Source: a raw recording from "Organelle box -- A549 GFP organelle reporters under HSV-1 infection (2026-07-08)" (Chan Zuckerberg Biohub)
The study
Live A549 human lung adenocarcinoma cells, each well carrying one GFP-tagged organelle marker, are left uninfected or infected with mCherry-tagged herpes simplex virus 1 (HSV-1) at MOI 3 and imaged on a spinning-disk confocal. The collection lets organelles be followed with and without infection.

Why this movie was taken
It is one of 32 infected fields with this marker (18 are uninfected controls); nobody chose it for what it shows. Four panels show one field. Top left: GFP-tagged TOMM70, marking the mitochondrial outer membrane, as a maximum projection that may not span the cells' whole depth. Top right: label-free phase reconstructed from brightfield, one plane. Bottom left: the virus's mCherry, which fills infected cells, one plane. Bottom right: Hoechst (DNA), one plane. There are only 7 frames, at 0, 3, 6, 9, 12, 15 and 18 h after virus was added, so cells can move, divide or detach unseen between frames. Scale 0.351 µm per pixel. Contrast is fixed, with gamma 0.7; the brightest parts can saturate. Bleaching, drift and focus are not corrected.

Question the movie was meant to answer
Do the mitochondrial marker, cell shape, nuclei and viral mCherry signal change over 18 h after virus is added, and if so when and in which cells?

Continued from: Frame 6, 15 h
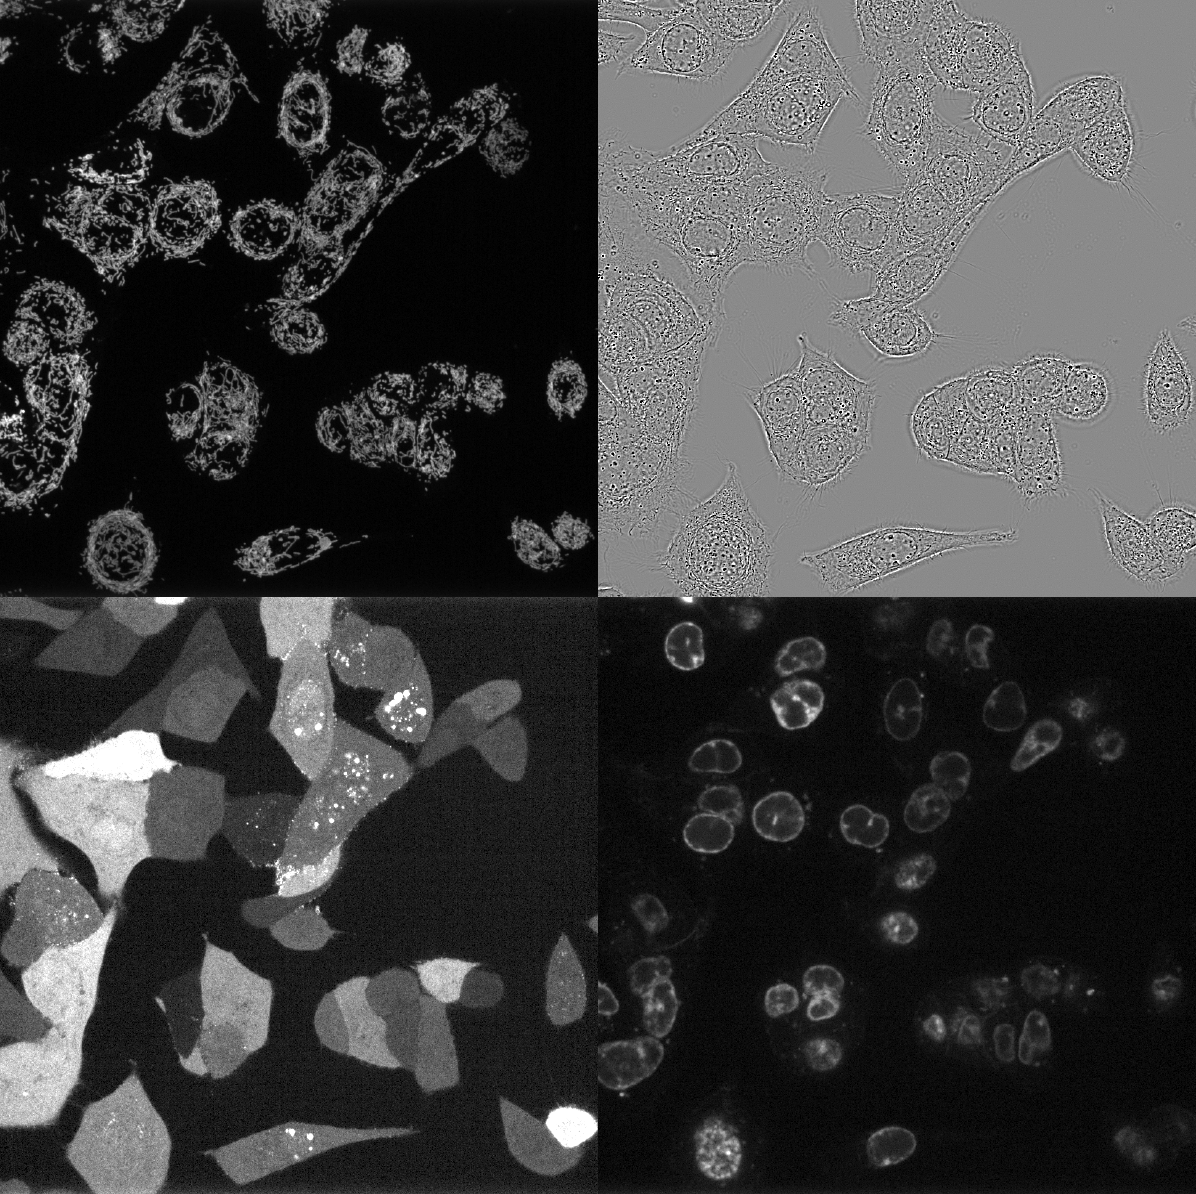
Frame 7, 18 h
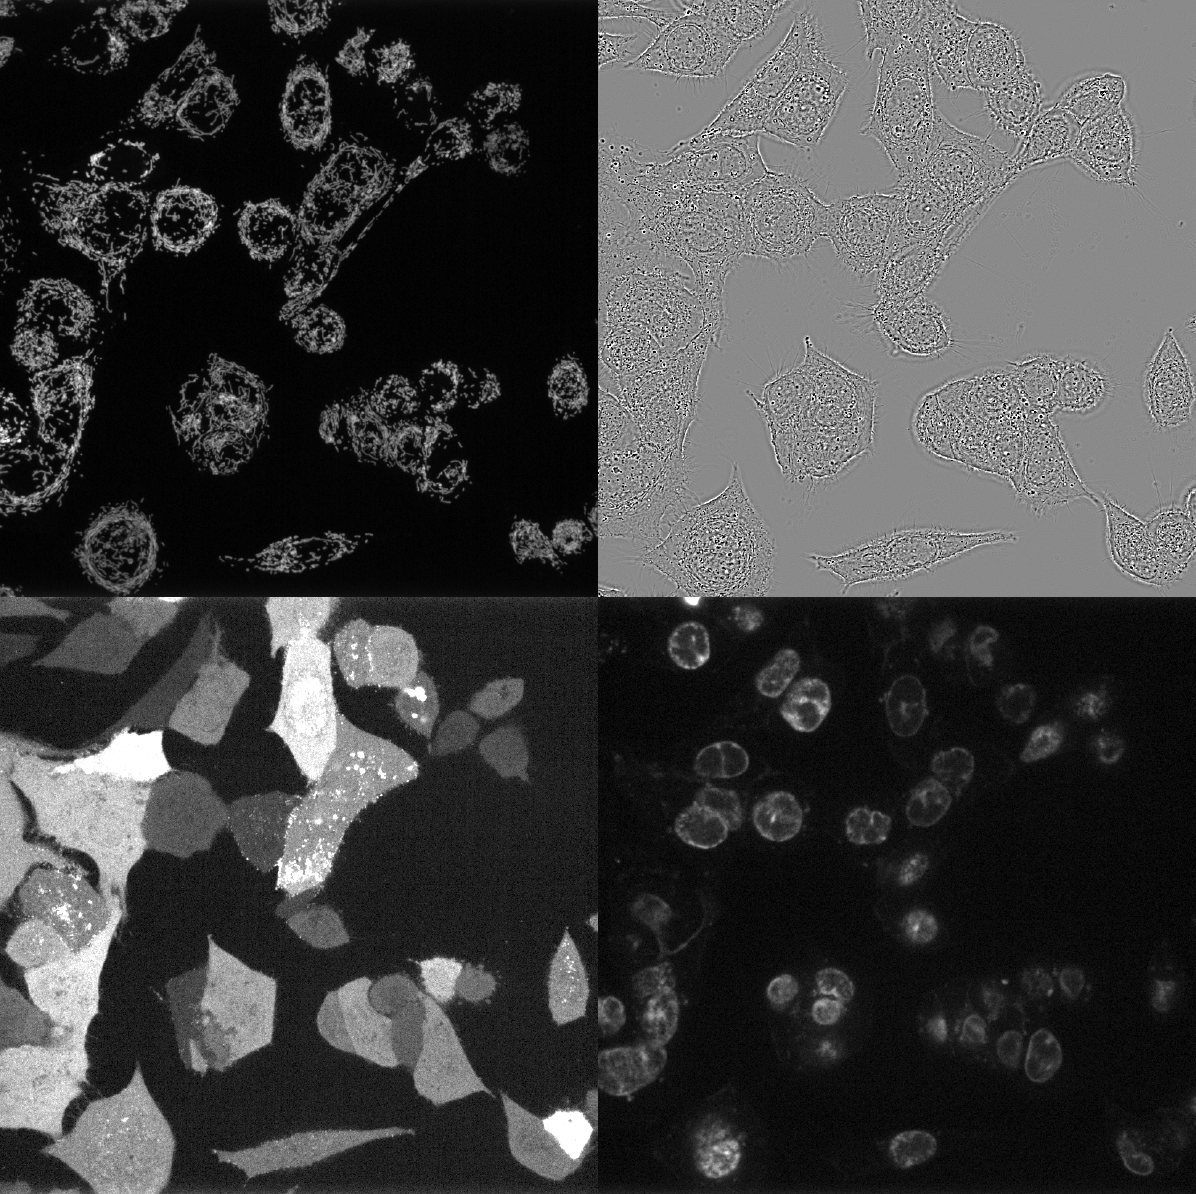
Infected cells are still accumulating viral protein at 18 h and remain attached, with no sign of widespread lysis. mCherry rises most in the elongated upper-central cell, including over its nucleus, and in a lower-island cell that has also spread and extended a process to the neighbouring pair. Expression therefore has not yet stopped motility.

A further fusion may be under way. The sharp border between the leading spindle cell and the binucleate cell above it has given way to a graded fall in mCherry; puncta crowd that zone, so overlap remains possible. In the lower central island, one border has turned ragged but keeps its brightness step, suggesting overlapping or interdigitating membranes instead.

The slender cell beside the right-hand pair has pulled its body up to one end, leaving a thin tail that still holds mitochondria. The lowest spindle cell has lost its large puncta, and its tail threads have become short pieces; fission or weakened microtubule tracks could explain the latter. Collars and threads persist, but networks across the field are now the most broken of the series. Uninfected fields also end with more short pieces, so this late state alone cannot be assigned to virus.

Several nuclei that looked nearly empty at 15 h again show internal strands or speckles, so that apparent merging of compartments may partly have been focus.

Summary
HSV-1 delivers its genome to the nucleus and uses the host's machinery to transcribe it, replicate its DNA and make protein; mCherry reports part of that output. No mCherry was detectable at 0–3 h. By 6 h three cells were clearly and about six faintly positive, by 9 h many, and by 12 h nearly all. Levels then rose unevenly to 18 h.

From 6 h, and more widely from 9 h, chromatin withdrew into rims and strands around Hoechst-poor spaces, consistent with viral replication compartments; uninfected nuclei stayed textured. Internal strands seen again at 18 h weaken my 15 h idea that compartments had merged. Mitochondria lengthened to 6 h, then shortened again by 18 h. Islands retracted at 6–9 h and partly re-spread by 12 h. Cells stayed largely attached, without evident mass lysis. Most neighbours kept sharp mCherry borders, but a few groups probably fused from 9 h. In-focus nuclei did not increase and no mitotic figure was seen, whereas uninfected fields kept dividing.

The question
Largely answered. Viral mCherry is absent at 0–3 h, clear in three cells at 6 h, in many at 9 h, and brighter in most at 15–18 h. Nuclei change convincingly from textured at 0 h to partitioned or rimmed at 9–18 h, but not in step, and focus limits the detail. Cell shape changes with infection: cell cover falls from about 78% to 60% of the field by 9 h and stays near 62%, and two other infected fields also shrink, while three uninfected fields fill in. Mitochondrial lengthening by 3–6 h also recurs in those infected fields and is minimal in the uninfected ones. Later shortening only returns the network to about the uninfected level, and perinuclear collars occur without virus, so neither is clearly viral. TOMM70-GFP dims by about a third, but by about a quarter in two uninfected fields too, so bleaching probably explains most of it. These are few fields, and those from one well are not independent.

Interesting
1. Chromatin partitioning can precede detectable mCherry. At 9 h an upper-island nucleus was divided while its cell was still at background; the cell was positive by 12 h. Replication may begin before much reporter accumulates. Moderately sure; test with ICP8 or EdU labelling, with and without a viral polymerase inhibitor.

2. Early expression did not ensure high expression. The lower central cell, positive at 6 h, levelled off from 12 h, while the upper-central cell, undetectable at 9 h, became several times brighter by 18 h. Infection may have stalled, or host state may limit output. Low to moderate confidence, because identity across gaps is inferred and rounding alters a single plane; test by tracking every few minutes and measuring viral transcripts in single cells.

3. Rounding was reversible. The isolated lower cell was a ball at 6–9 h, then re-spread by 12 h with mCherry present, and stayed spread to 18 h. Quite sure of the reversal, unsure of its cause; test with actin and focal-adhesion reporters and ROCK inhibition.

4. Some infected cells probably fused. Two cells with TOMM70-GFP differing nearly twofold at 6 h shared one intermediate network, adjacent nuclei and even mCherry from 9 h, and another field of this well has rows of nuclei in one even cytoplasm. Fusion could let viral products and mitochondria pass between cells. Fairly sure; test with a membrane marker, mixed cell labels and frequent imaging.

